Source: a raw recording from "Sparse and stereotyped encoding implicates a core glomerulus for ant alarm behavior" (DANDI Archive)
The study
The authors image odour-evoked calcium signals in the antennal lobe, the brain's first smell centre, of living clonal raider ants (Ooceraea biroi). They ask how alarm pheromones are represented across its glomeruli and how alike this is between individuals.

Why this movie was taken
It is one of many recordings in which different ants receive alarm pheromones, general odorants or paraffin oil (negative control). It was not chosen for what it shows and may be uneventful. Here a worker 97-104 days into adulthood gets the alarm pheromone 6-methyl-5-hepten-2-one (3%) from 2.3 to 7.3 s. Olfactory sensory neurons express GCaMP6s (Orco-QF2, QUAS-GCaMP6s), brighter when calcium rises; their axons end in the glomeruli. Two-photon imaging of the right lobe; up is lateral, right is anterior, though the picture may be rotated or mirrored. Left: fluorescence, dim planes brightened. Right: rise over the first two volumes, black 0% or less to white +150%; falls are not shown. Both are maximum projections of 8 of 33 planes, 15 µm apart (35-140 µm deep), so depth is lost. 40 volumes, about 1.2 s apart, 0-47.18 s; 0.385 µm per pixel. Sideways shifts were corrected; bleaching and depth drift were not, and movement can cause speckle, patches or bright edges at right.

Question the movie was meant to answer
Does fluorescence in the antennal lobe change around the odour delivery, and if so where, when and for how long?

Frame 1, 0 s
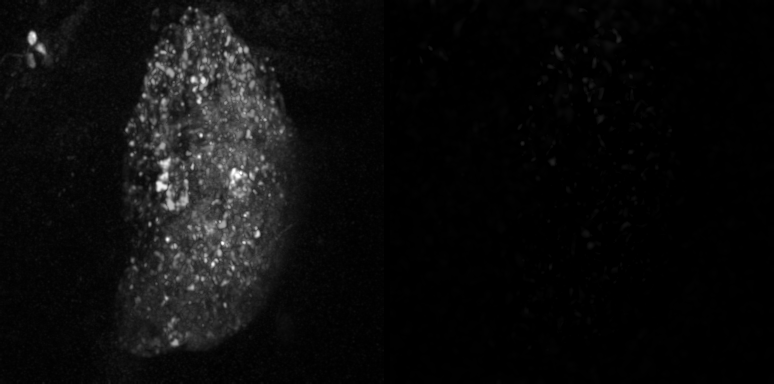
The olfactory sensory neurons are at rest, waiting for an odour. Their cell bodies sit in the antenna and send axons into this antennal lobe, where axons sharing a receptor type generally converge on one glomerulus and pass their signal to projection neurons and local interneurons. In clonal raider ants the lobe holds roughly 500 glomeruli. Only the Orco-expressing sensory neurons carry GCaMP6s, so the signal reports calcium in their axons and terminals, where calcium entry drives transmitter release, and not the firing of their targets.

The axon terminals fill the elongated lobe with a diffuse glow dotted with bright puncta and a few intense clumps, probably dense varicosities or strongly expressing axons. This resting brightness mixes GCaMP6s amount with baseline calcium, so a bright spot need not be active. A small bright cluster behind the lobe, perhaps a few labelled cell bodies, lies outside the glomeruli.

The rise map is almost black, with faint specks scattered over the lobe. This volume forms half of its own baseline, so that is expected. From 2.3 s, 6-methyl-5-hepten-2-one will test whether an alarm pheromone recruits a few glomeruli or many, and for how long.

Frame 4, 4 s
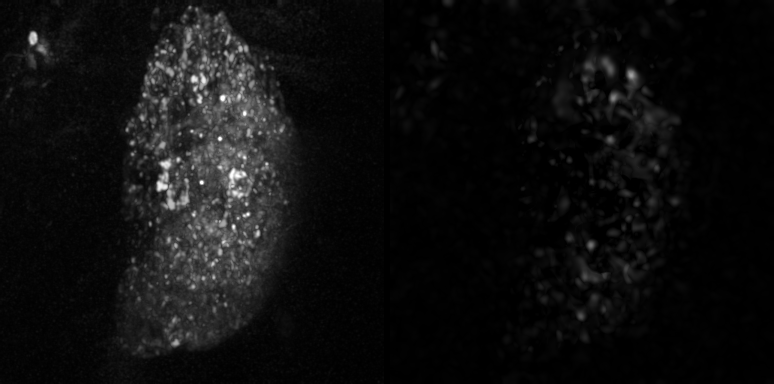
The sensory axons have not yet given a clear odour response, although the ant is now about 1.3 s into the 6-methyl-5-hepten-2-one delivery. The rise map has filled with weak specks and crescents across much of the lobe. They were already increasing in the volume around odour onset, and a smooth band near the medial end came and went within that volume. Puncta have also changed in the resting fluorescence, and part of the cell cluster behind the lobe has dimmed. A slight depth shift of the brain would explain much of this, by bringing different varicosities into the sampled planes.

The best candidates for real calcium entry are a few soft, stronger patches in the lateral part of the lobe, one of which persists from the previous volume. They could be terminals of odour-activated neurons, but none yet fills a clear glomerulus. The large bright clumps show no comparable rise. A true response should hold its position and grow while the odour lasts.

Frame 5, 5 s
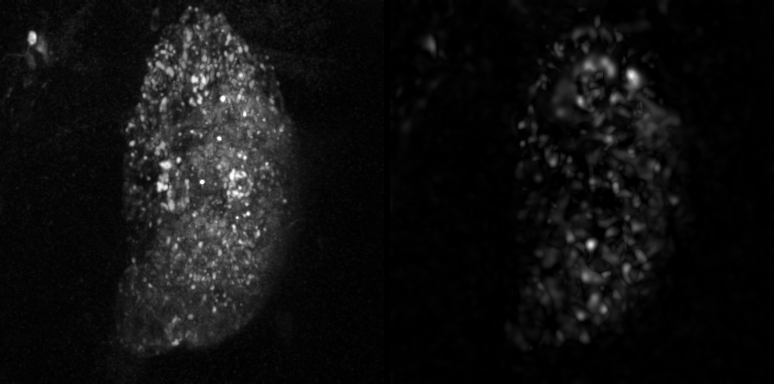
The brain has probably shifted in depth, and no glomerulus yet gives a clear response to 6-methyl-5-hepten-2-one about 2.5 s into delivery. Sensory terminals in the lateral lobe brightened most: the patch near the anterolateral margin and the short arc beside it kept their places and strengthened, while a fainter, smooth area just behind the arc also persists. Growing in place is what calcium entry into terminals of activated neurons would produce, with GCaMP6s adding its own slow rise.

However, specks have multiplied throughout the lobe and reach its posterior edge, and part of the posterior bright clump has faded, which fits displacement better than widespread activation. In another recording of this ant, given 4-methyl-3-heptanol, a very similar lateral pattern appears long after the odour, so these patches more likely mark a brain position. One compact medial spot that grew in place is punctum-sized and may be a varicosity moving into a sampled plane. It is also early: in related work on this lobe, calcium responses were typically not detected in the first five volumes [PMC11265976].

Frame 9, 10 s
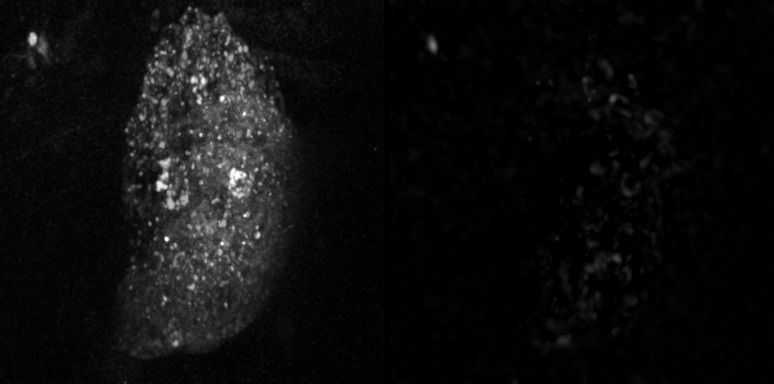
Sensory terminals in the bright central clump have probably begun to respond to 6-methyl-5-hepten-2-one, while the brain moved back toward its baseline depth. The clump's medial rim brightened at 8 s, about 6 s after the stated onset. At 10 s the rest of the lobe had nearly regained its starting appearance, yet the clump stayed about a tenth brighter than at the start. Local calcium entry would do this, though it is still a small change. In another recording of this ant, 4-methyl-3-heptanol first lit a neighbouring glomerulus at the same time, so the delay is plausible; odour travel and the slow rise of GCaMP6s may both add to it.

The lateral terminals behaved differently. They held their signal for about one volume past odour offset, then lost nearly all of it together with specks across the whole lobe in one 1.2 s step, as the posterior clump regained brightness. GCaMP6s usually decays more gradually, so displacement explains this better. The medial spot agrees: strong at 6 s, gone at 7 s and back at 8 s, as a varicosity crossing a sampled plane would be.

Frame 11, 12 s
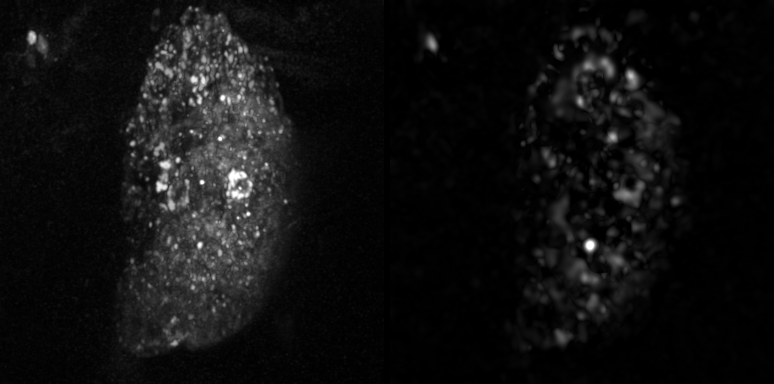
Calcium in the sensory terminals of the central clump has probably kept rising, now about 4.7 s after 6-methyl-5-hepten-2-one ended. At 11 s the lobe still looked close to its baseline, yet a ring of these terminals had strengthened; by 12 s it was a strong crescent, brighter than it had been at 8 s. A smaller patch at the medial end of the lobe also grew in place from 10 to 12 s and may be a second responding group. Few active sites would fit the sparse representation of alarm pheromones in this lobe [PMC11265976].

The brain has also shifted in depth again. By 12 s specks and crescents filled the lobe, the same medial varicosity was back at full strength, and the posterior clump had partly faded. The anterolateral patch, its neighbouring arc and the smooth area behind them returned with these, with no odour being delivered, so they look like part of the displacement pattern. Small head or gut movements of the living ant could push the brain, though none can be seen here. The shift probably strengthens the clump's crescent too, but does not explain the ring at 11 s.

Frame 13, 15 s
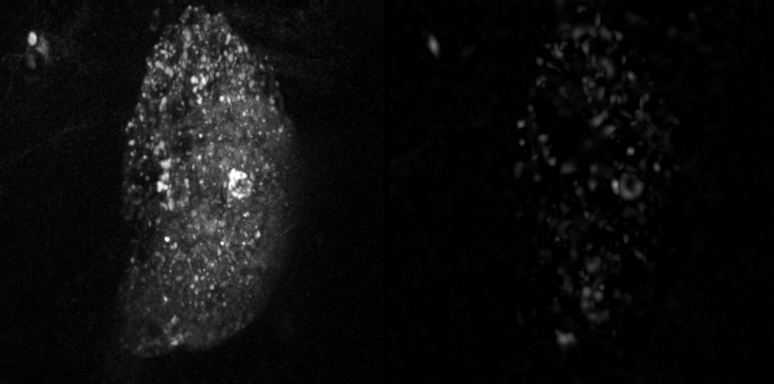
The central clump has kept its raised calcium through a movement of the brain, about 7 s after the odour ended. The lobe-wide pattern of terminals held almost unchanged from 12 to 13 s, then collapsed in one volume, yet the clump still carries a ring clearly stronger than at 11 s and remains about a quarter brighter than at the start relative to the rest of the lobe. The patch at the medial end also survived the collapse at full strength. Both are therefore hard to explain by displacement alone, and the ring is probably active terminals around a glomerulus's rim. The clump's shape has changed somewhat, so depth may add to its brightness.

Elsewhere displacement is the better reading. The anterolateral patch, its arc and the smooth area behind them faded with the specks, and the intense medial varicosity disappeared while a different bright punctum appeared posterior to it. Calcium clearance would dim each terminal in place, usually over more than one volume with GCaMP6s. The return is incomplete, since fine specks remain.

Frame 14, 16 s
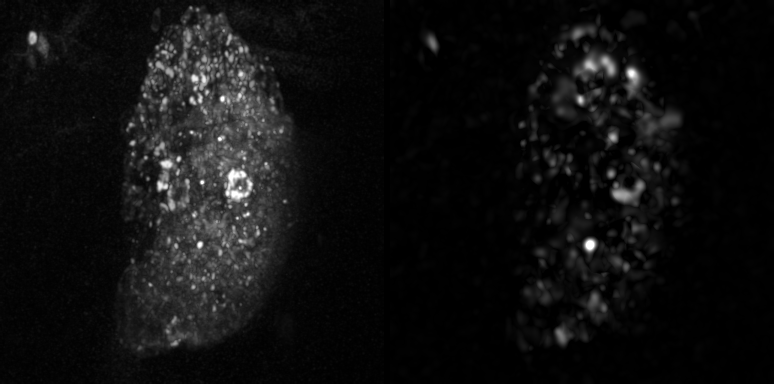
The brain has probably entered a third depth displacement, about 9 s after 6-methyl-5-hepten-2-one ended, while the central clump's calcium signal remains high. Sensory terminals in the lateral lobe brightened again where they did before: the anterolateral patch, its arc and the smooth area behind them. The intense medial varicosity returned at full strength as the punctum posterior to it vanished, reversing the swap at 15 s. Varicosities moving in and out of the sampled planes explain that exchange better than two axons switching activity in opposite directions.

The central clump now appears as a hollow ring, and its even rise has become a strong crescent on the medial side. A different slice through the same terminals probably explains the change of shape. It does not explain all of the strength: the crescent exceeds that at 8 and 12 s, when the lateral lobe was displaced in much the same way. Growing calcium in these terminals is the better account. The patch at the medial end also persists. Repeated returns without odour leave the lateral patches poor evidence for an alarm-pheromone response.

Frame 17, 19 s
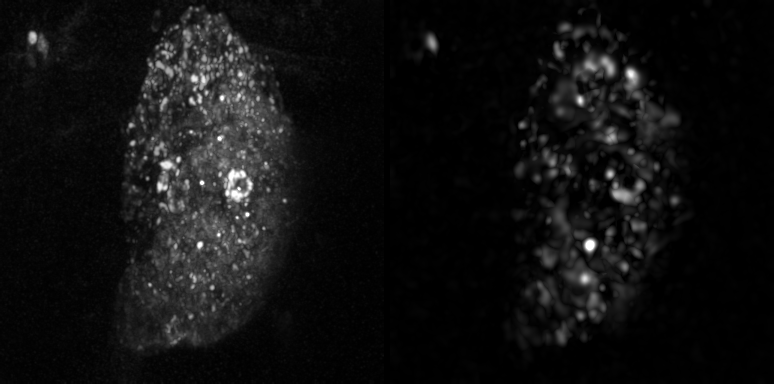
The responding terminals of the central clump have reached a plateau, about 12 s after 6-methyl-5-hepten-2-one ended. Their strong crescent changed little over four volumes, so calcium there remains raised or clears very slowly; lingering odour could also sustain it, but that is a guess. The patch at the medial end instead faded over the last few volumes, gradually and in place, as calcium clearing after a brief response would do. It may be a second, shorter-lived response to the pheromone.

The third displacement has become a sustained shift of the brain. The anterolateral patch, its arc and the intense medial varicosity all held. At 18 s a smooth curved band appeared medial to the posterior clump, along with a soft spot medial to the intense varicosity, while weak signal spread around both; at 19 s the spot was slightly stronger. A small tilt or deepening probably brought different neuropil into the sampled planes. Late or spontaneous calcium entry could produce the soft spot, but its onset alongside many unrelated specks makes an alarm-pheromone response there unlikely.

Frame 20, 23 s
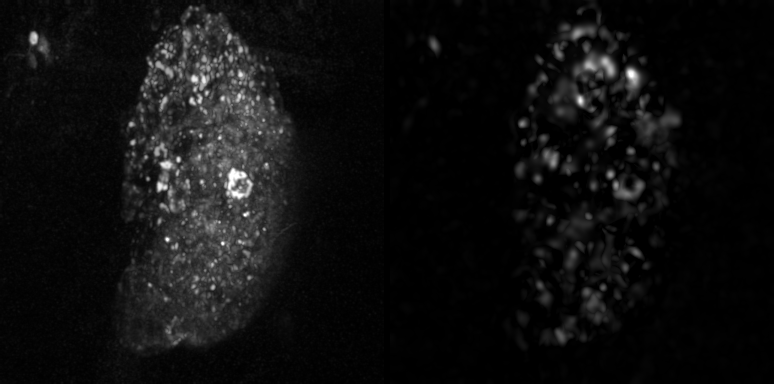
The brain has probably made another small, uneven depth shift, about 16 s after 6-methyl-5-hepten-2-one ended, while the central clump stays brighter than at the start. Sensory terminals changed little until 22 s. By 23 s the intense medial varicosity was gone, a bright punctum lay posterior to it, as in the swap at 15 s, and the clump's crescent had weakened to a more even ring. The sudden step fits a different slice through the clump; its remaining rise fits the lasting calcium signal seen since 11 s. The anterolateral patch, its arc and the smooth area behind them persisted, so the lateral lobe probably moved less or its larger structures tolerate the shift. That repeats the dissociation at 7 s and gives these patches no clear link to the pheromone.

The soft medial spot behaved differently: it faded in place over the volumes before this jump, while the varicosity beside it stayed bright. Calcium clearing after spontaneous activity could do that, making activity there somewhat more plausible than I suggested at 19 s. The curved band faded alongside it, however, so slow local drift remains possible.

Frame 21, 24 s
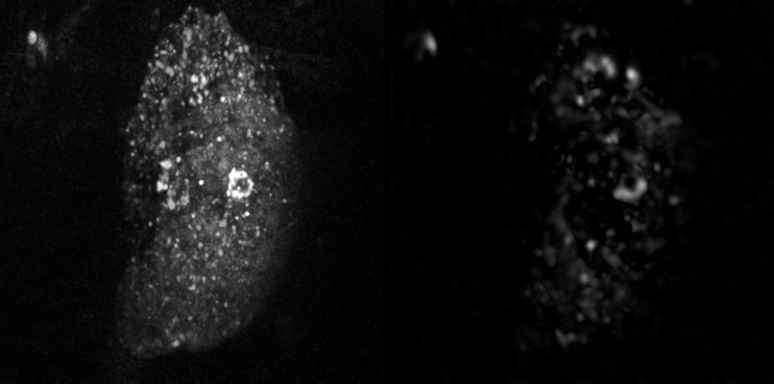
The brain has probably shifted in depth yet again, about 17 s after 6-methyl-5-hepten-2-one ended. Within one volume, sensory terminals along the posterior side of the lobe lost most of their specks, while the weak ring on the central clump became a brighter crescent on its medial and anterior sides. A smooth band also reappeared medial to the posterior clump, whose own parts changed shape. Opposite changes in neighbouring terminals, along with a stronger rise in the cluster behind the lobe, fit a new set of sampled planes better than one odour-driven calcium change.

The anterolateral patch and its arc weakened slightly but held their places, so they again tolerate a shift that rearranges smaller varicosities. The band's abrupt return favours displacement as the cause of its earlier fading, and so weakens the case I made for calcium clearance in the soft spot that faded beside it. Local spontaneous activity cannot be excluded.

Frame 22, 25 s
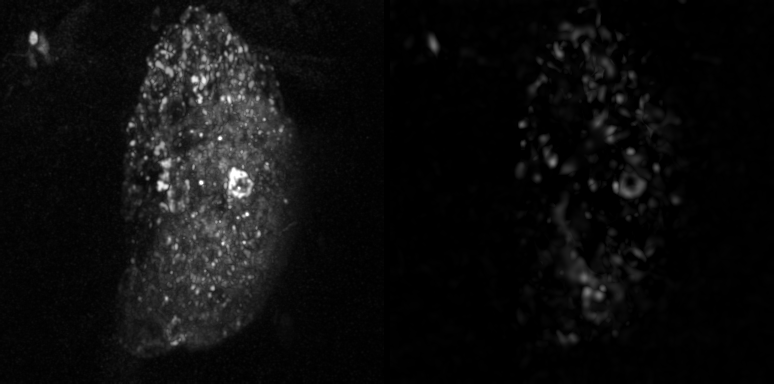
The brain has probably moved in depth once more, about 18 s after 6-methyl-5-hepten-2-one ended, and this time the lateral terminals did not withstand it. In one volume the anterolateral patch shrank to a faint speck, its arc dimmed to a trace and the smooth signal near them largely faded, after holding since 16 s. Meanwhile sharp specks returned along the posterior margin and filled the lateral lobe, and the central clump's crescent became a weaker, more even ring. The cluster behind the lobe dimmed too. Calcium clearing from a few glomeruli would not bring up so many unrelated varicosities at once.

A faint ring with a bright spot has also appeared in the medial lobe. It could be terminals around a glomerulus's rim, but its arrival with the lobe-wide change favours newly sampled neuropil. The lateral patches' tolerance of earlier shifts therefore had limits, and does not mark them as odour-activated.

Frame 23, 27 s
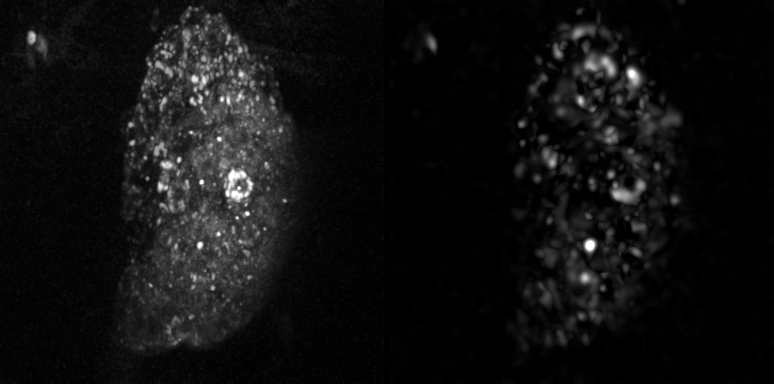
The brain has probably swung back to the displaced depth it held from 16 to 22 s, now about 19 s after 6-methyl-5-hepten-2-one ended. Within one volume, the sensory terminals recovered much of that earlier pattern: the anterolateral patch, its arc and the smooth area behind them returned, the intense medial varicosity reappeared at full strength, and the central clump regained its strong medial crescent. The faint ring in the medial lobe disappeared as they did. Separate axons are unlikely to restore such a combination together, whereas a brain moving between a few recurring positions would. Muscle or gut movement could drive this, but that is a guess.

A soft spot has also returned medial to the varicosity, apparently the one that faded before 23 s. Its reappearance with the whole pattern further weakens my suggestion of spontaneous activity there. The lateral patches still track displacement better than odour, although small calcium changes could be hidden beneath it.

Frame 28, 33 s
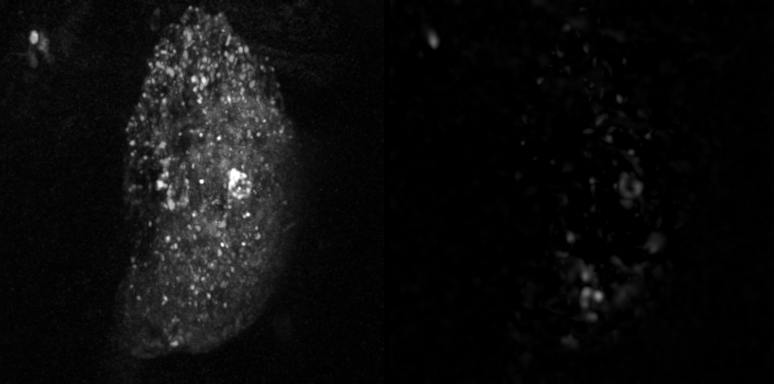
The central clump's terminals still hold raised calcium about 25 s after 6-methyl-5-hepten-2-one ended, and a return of the brain close to its baseline depth now makes this clear. The sensory terminals held the displaced pattern nearly unchanged until 30 s. At 31 s the posterior margin lost many specks while the lateral patches stayed strong, so the return may have begun unevenly. One volume later almost the whole pattern collapsed, including the anterolateral patch, its arc and the intense medial varicosity. Bleaching or calcium clearance would dim terminals more gradually.

The clump changed from an open ring to a lopsided mass, so depth shaped the strength of its crescent. Yet a ring remains in the rise map, stronger than at 10 s in a similarly quiet lobe, and the clump is about a quarter brighter than at the start relative to the rest of the lobe. A lasting response of one glomerulus explains this better than position alone. A small pair of soft spots now stands out in the medial lobe; appearing during this jump makes newly sampled neuropil likelier than activity.

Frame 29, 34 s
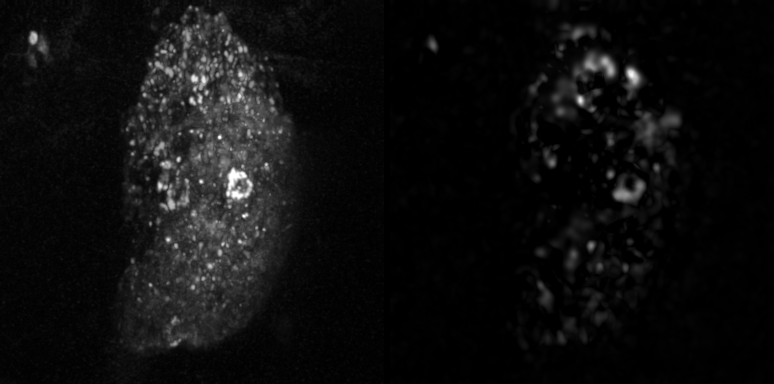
The brain has probably left its near-baseline depth again, about 27 s after 6-methyl-5-hepten-2-one ended, so the return at 33 s was brief. Within one volume, terminals in the lateral lobe regained the anterolateral patch, the arc beside it and the smooth area behind them, with the soft rise near the anterior margin that has accompanied them since 4-5 s. The central clump opened from a lopsided mass into a hollow ring, and its rise became a stronger crescent, thickest medially. The step comes from the new depth, but it adds to a calcium signal the clump already carried before the jump. The pair of soft medial spots vanished as weak specks spread there, which supports newly sampled neuropil over active terminals.

This is not an exact repeat of the earlier displacement, because the intense medial varicosity has not returned at full strength and much of the posterior and medial lobe remains dark. The brain may have tilted or stopped at a different depth. Spontaneous calcium entry could add to the smooth lateral and anterior patches, but their abrupt arrival offers no clear link to the pheromone.

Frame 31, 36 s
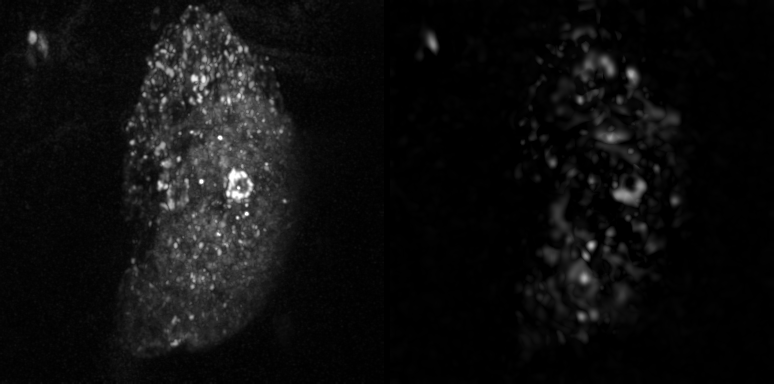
The brain has probably moved further from its baseline depth, about 29 s after 6-methyl-5-hepten-2-one ended, in two steps. At 35 s most sensory terminals kept the pattern of 34 s, but the medial varicosity regained its strong rise. One volume later, the anterolateral patch, its arc and the broad anterior rise all weakened, while a lens-shaped soft patch with a fainter band beside it appeared between the lateral terminals and the central clump. The curved band medial to the posterior clump and the soft spot medial to the varicosity returned too, and the cluster behind the lobe strengthened.

The central clump's crescent barely changed, so this shift was probably uneven, perhaps a tilt. The lens-shaped patch is smooth enough to be terminals of one glomerulus becoming active, but it arrived amid many new specks and puncta, so newly sampled neuropil is likelier. The soft spot has again returned with displacement, which argues further against spontaneous activity there.

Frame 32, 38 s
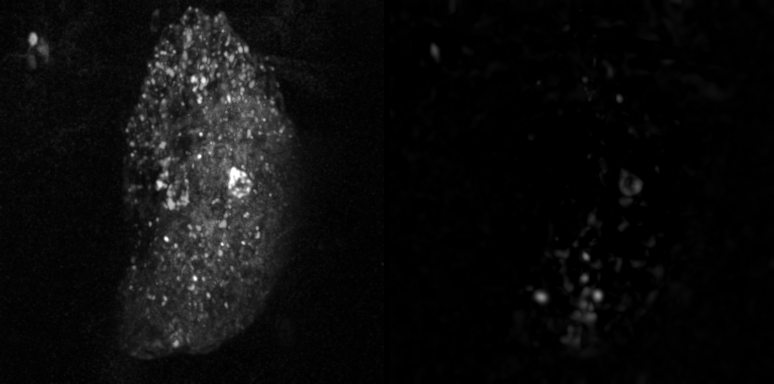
The central clump again stands out once the brain returns close to its baseline depth, about 30 s after 6-methyl-5-hepten-2-one ended. Within one volume, the sensory terminals lost nearly all of the displaced pattern: the anterolateral patch, the curved band medial to the posterior clump and the soft spot medial to the varicosity are gone, and the cluster behind the lobe dimmed. The lens-shaped patch vanished after a single volume, quicker than GCaMP6s would usually let calcium clear, so it was more likely neuropil passing through a sampled plane. The central clump closed into a lopsided mass, but a ring of raised signal remains, and it is still about a quarter brighter than at the start relative to the rest of the lobe. Its response is fading slowly at most.

Two soft spots also stand out in the medial lobe. The anterior one was present at 33 s, so it belongs to this brain position. The posterior one is new and was absent at 33 s at a similar depth. It could be spontaneous activity in a few axons, or a varicosity brought in by a slightly different position.

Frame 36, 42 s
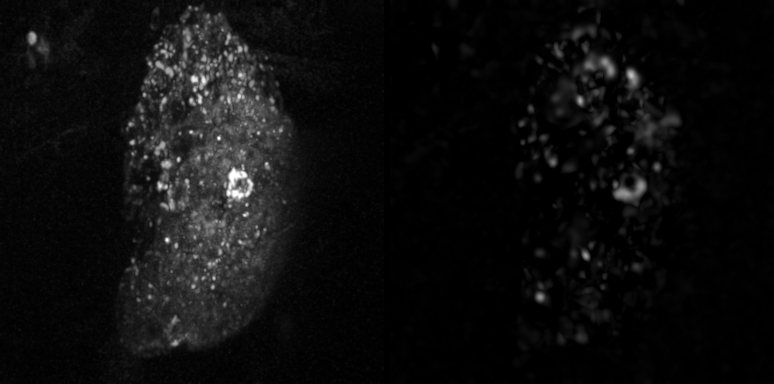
The brain has probably shuttled between at least two displaced positions, ending about 35 s after 6-methyl-5-hepten-2-one stopped. Sensory terminals around the central clump first strengthened as a ring, then as a medial crescent at 40 s, when a lens-shaped patch and the curved band near the posterior clump appeared, much as at 36 s. Most of this dimmed at 41 s. One volume later, the anterolateral patch, its arc and the smooth area behind them returned strongly, specks spread along the posterior margin, and the lens, band and rise in the cluster behind the lobe were lost. Such exchanges between separate structures fit changing depth better than calcium entry. The clump's rise varied with these moves but never disappeared, as expected if displacement rides on a lasting response there.

The posterior medial soft spot, new at 38 s, held through these changes and only shrank at 42 s, after its anterior neighbour had faded. That independence from brain position makes spontaneous activity possible, but a structure tall enough to tolerate the shifts would do the same. It arose far too late to be linked to the odour.

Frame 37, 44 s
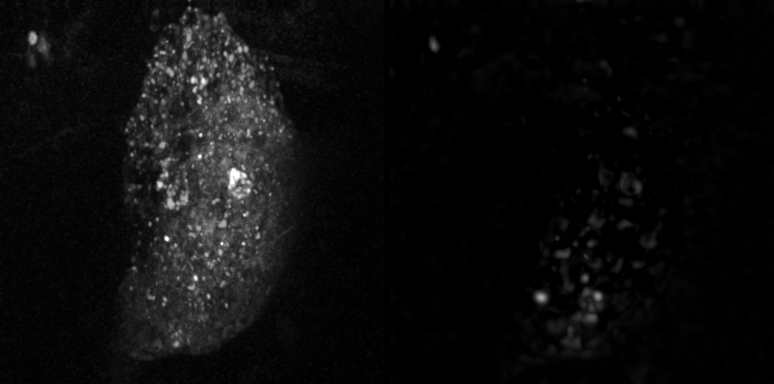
The brain has probably returned close to its baseline depth once more, about 36 s after 6-methyl-5-hepten-2-one ended. Within one volume, the sensory terminals of the lateral lobe lost the anterolateral patch, the smooth area behind it and almost all of the arc, and the posterior clump brightened. The central clump closed from a hollow ring into a lopsided mass whose strong crescent became a weak ring, as at 33 and 38 s. Calcium clearance would not reshape a clump or brighten its neighbour, so the step is displacement. Even so, the clump remains about a fifth brighter than at the start relative to the rest of the lobe. Its weak ring has declined slightly since 33 s, as a slowly clearing response would.

The return is uneven, since weak specks remain through the medial lobe. There the posterior soft spot has strengthened again, and its anterior neighbour has reappeared on a faint ring, as at 33 and 38 s. The neighbour follows brain position. The posterior spot does not, having held through displaced volumes and been absent at 33 s, so spontaneous activity there stays possible.

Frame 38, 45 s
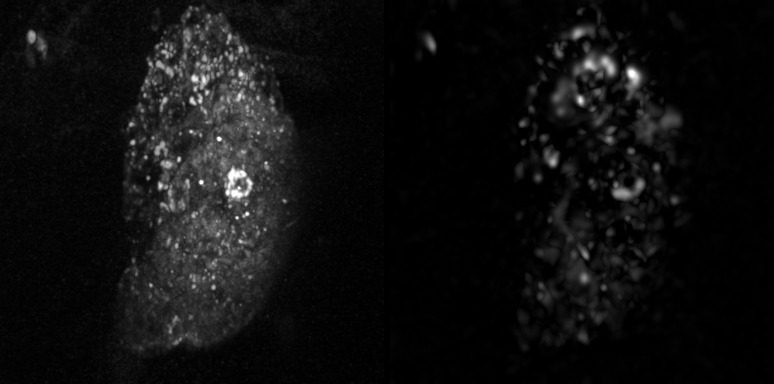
The brain has probably swung back to the displaced position it held from 16 to 22 s and from 27 to 31 s, now about 38 s after 6-methyl-5-hepten-2-one ended. Within one volume, sensory terminals in the lateral lobe went from almost no rise to their familiar strong pattern: the anterolateral patch, the arc beside it, the smooth area behind and the soft rise near the anterior margin. The patch is about as strong as during odour delivery, though weaker than at 28-29 s, so this pattern needs no odour.

The central clump opened from a lopsided mass into a hollow ring in the same step, and its rise again became a strong medial crescent. Many puncta in the posterior clump dimmed, and the anterior medial spot vanished with its faint ring. New sampled planes explain these opposite changes better than a late pheromone response, although the clump was already raised before the jump. The posterior medial soft spot faded strongly for the first time since 38 s, so it is not wholly independent of brain position.

